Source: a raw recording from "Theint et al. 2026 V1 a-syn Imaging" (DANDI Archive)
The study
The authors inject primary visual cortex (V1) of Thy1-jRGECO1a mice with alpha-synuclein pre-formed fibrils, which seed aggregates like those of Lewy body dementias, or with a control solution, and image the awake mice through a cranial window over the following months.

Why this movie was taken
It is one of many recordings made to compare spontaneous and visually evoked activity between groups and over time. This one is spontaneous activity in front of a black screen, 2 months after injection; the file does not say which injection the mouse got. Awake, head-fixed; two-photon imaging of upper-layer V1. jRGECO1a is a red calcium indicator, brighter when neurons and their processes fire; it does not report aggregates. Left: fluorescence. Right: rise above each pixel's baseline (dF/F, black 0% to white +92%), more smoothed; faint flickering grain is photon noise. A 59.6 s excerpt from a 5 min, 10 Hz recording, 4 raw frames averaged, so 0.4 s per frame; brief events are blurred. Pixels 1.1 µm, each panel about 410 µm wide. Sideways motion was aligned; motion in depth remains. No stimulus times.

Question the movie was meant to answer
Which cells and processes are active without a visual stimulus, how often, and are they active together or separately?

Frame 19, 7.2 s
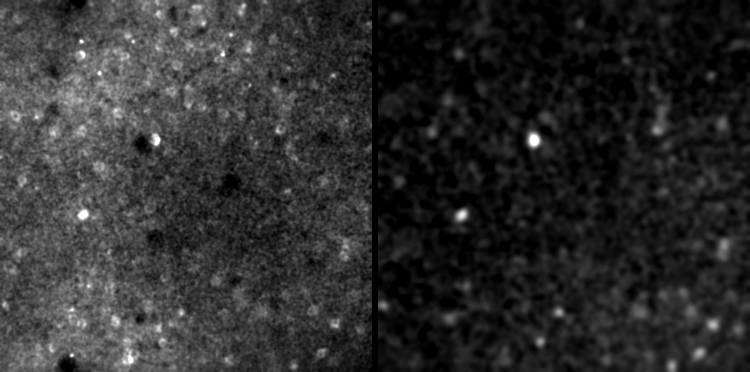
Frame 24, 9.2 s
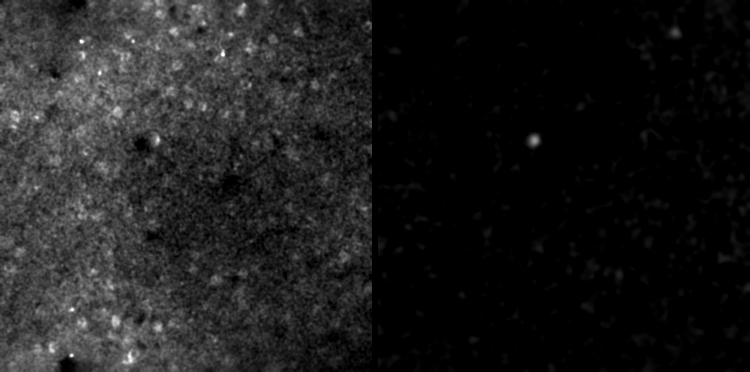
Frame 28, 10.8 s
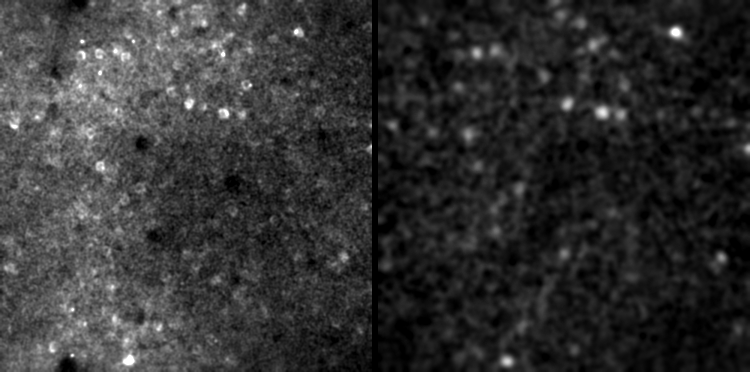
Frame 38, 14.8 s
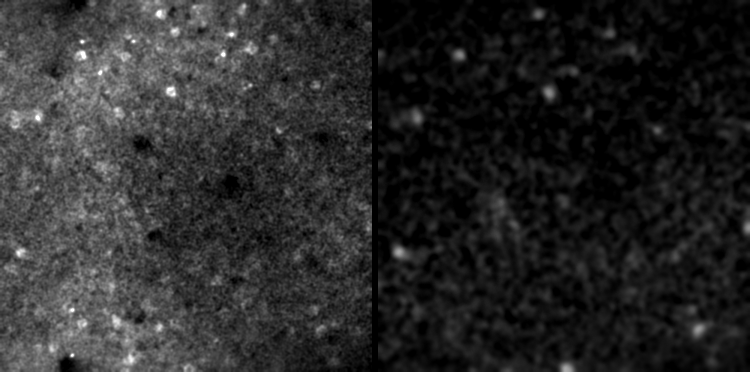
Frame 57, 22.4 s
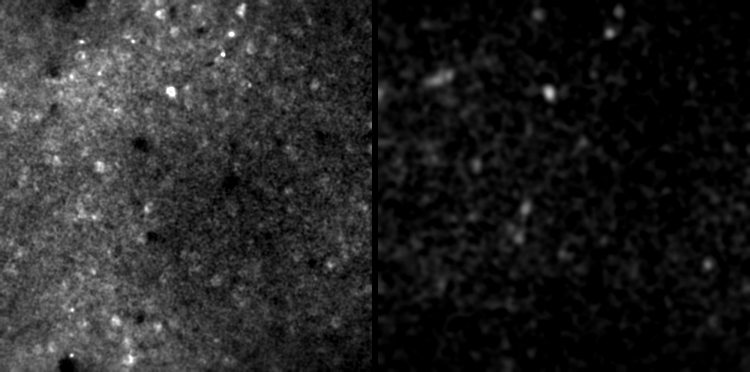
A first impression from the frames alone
Neighbouring neurons take different phases of the network cycle: one fires mostly as shared activity falls, its neighbours at the peaks. Seen: at one fixed soma position, activity appears at 3.2, 14.8-15.2, 22.0-22.4, 30.4 (weak), 34.8, 38.8 (weak), 45.6 (weak) and 50.8 s. Several of these come about 0.4 to 1.6 s after a shared rise (2.8, 13.6, 29.6, 33.6, 44.8, 50.4 s), and the cell is not evident in the frames shown at the peaks of 10.8, 29.6, 33.2, 48.0 and 55.6 s. The neighbour that bursts at 33.2 s returns at the same position at 48.0 and 55.6-56.0 s, all broad rises (it is also weakly raised at 18.4 s). Another neighbour fires at 10.8 and 29.6 s, again broad rises. Exceptions: 22.4 s precedes the 22.8 s rise and 38.8 s lies within one. Inference: beyond private input, some cells may be released when shared drive or shared inhibition ends, giving a phase preference that varies between neighbours. The notes called these cells independent and did not identify the 33.2 s burster as one of the pair at 55.6 s.

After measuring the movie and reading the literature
One neuron's "late" firing is probably chance timing
Three neighbouring nerve cells in mouse visual cortex really do flash at different times, but the one said to fire as shared activity fades starts 8 of its 12 flashes in a falling stretch, when chance alone gives about 6, so a special late timing is not shown in this minute of recording.

The decisive test, the full 5 min recording at 10 Hz, could not be run: only one minute at 0.4 s per frame is available. In that minute the claim came out unsupported.

The first reader proposed that one V1 neuron (A) fires as shared activity falls, while neighbours 25-30 µm away fire at its peaks. The cells are real: A, B and C are separate ring-shaped somata, B does return at 48.0 and 55.6-56.0 s, and their events survive neuropil subtraction.

The phase claim weakens once every event is measured. A's '3.2 s' event begins at 2.4 s, in a shared rise; its '22.4 s' event begins at 21.2 s; four events were missed. B also fires at 19.6 and 38.0 s, away from large shared peaks. Of A's 12 corrected onsets, 8 lie in falls, where shifted controls give 5.6 (p=0.13); automatic onsets give 5 of 8 (p=0.30). Mean slope is p=0.035 only with the reader's own times. A does not differ significantly from B, C or D (p=0.18, 0.12, 0.08). Shared peaks recur every 3.25 s on average, so about 45% of random moments already fall 0.4-1.6 s after one.

Across this movie, 0 of 84 cells prefer falls and 3 of 117 are late by lag, both chance. What does vary is zero-lag coupling strength, beyond chance in 4 of 4 spontaneous movies; C follows the population more than A does (0.45 vs 0.13, p=0.019). That is a known kind of result in mouse V1 (PMC6557841). Phase relative to population rate has been studied, at slower timescales, in prefrontal cortex (PMC6458908).

Evidence against my reading: A leans late on every count. Power for one cell is 22-66%; a 20% late minority with 60% purity would be found only 35% of the time. In another mouse (rec_16236137) 8 of 97 cells are late, more than chance (p=0.0045), 6 of 8 also when only rises are used. The other two spontaneous movies outside this one show no excess (2 of 71, 3 of 110), and halves of the clips agree poorly (r -0.03 to 0.17). So a small late minority in some recordings stays open, but it does not rescue A.

Processing: four-frame averaging blurs onsets by up to 0.4 s, and a one-minute excerpt with 8-12 events invites chance patterns; this suffices to produce the reported one. Depth motion and brightness are shared by neighbours and cannot make one soma late; removing the vessel signal changes nothing. Independence, private input and release from inhibition are inference. The source paper could not be opened.

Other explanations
1) A true but weak late preference in A (about 15%). For: 8 of 12 onsets in falls, and a late minority in another mouse. Against: p=0.13-0.67 across definitions. Release from inhibition is a guess with no test here.
2) Indicator decay or 0.4 s averaging makes a synchronous burst look late (about 3% as the main cause). It explains the '3.2 s' reading (rise at 2.4 s), not the separate onsets at 15.2, 30.4 and 34.8 s. In rec_16236137 late asymmetry does not track trace autocorrelation (r=-0.07), which argues against slow decay there.
3) Neuropil bleed, depth motion or common brightness (about 2%). Somatic events survive subtraction and differ between neighbours; a vessel lumen correlates with the shared trace (r=0.47), but removing the vessel signal leaves A's result unchanged (8 of 12, p=0.11; slope p=0.34). After subtraction the vessel itself reads r=-0.79 with neuropil, so 0.7 over-subtracts in dark places and zero-lag coupling may be biased.

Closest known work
Nearest opened: PMC6458908 (passages), Okun 2019, mouse medial prefrontal cortex. Same: each neuron's coupling and phase relative to local population rate. There, a substantial proportion of neurons are anticorrelated on slow but not fast timescales, and slow phase preference is bimodal. Differs: prefrontal, electrophysiology, much slower than the about 1 s lag claimed here. PMC6557841 (passages), mouse V1 upper-layer two-photon spontaneous activity. Same: cells differ in network coupling (choristers and soloists in pyramidal cells). Differs: zero-lag coupling, no phase claim for pyramidal neighbours; SST cells have delayed membrane-potential activity in whole-cell recordings. Abstracts only: PMC13171287 (soloists and choristers against ON/OFF state, macaque V1/V4), PMC5519560 (V1 neuropil), PMC7224697 (coupling and plasticity). Left as new: nothing for cell A; an untested possibility of a late minority of V1 cells.

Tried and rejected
Neuropil subtraction to see whether A's weak events vanish: they do not. Detrending the neuropil: A z about -0.6. Vessel regression: no change. Lag asymmetry is a weak single-cell detector (25% power for a fully trailing injected cell). My first draft said lag asymmetry was at chance in all four spontaneous movies; counting cells showed that this is wrong for rec_16236137, and I withdraw it. Close pairs (14-35 µm) correlate slightly more (0.098) than distant ones (0.056), no sign that neighbours are generally out of phase. Slope results lean to rising, not falling, onsets (7 of 74 in rec_16236137, p=0.004; 3 of 41, p=0.011; 2 of 4, p=0.005). Not run: the full 5 min at 10 Hz (not available here), and cell matching across sessions.

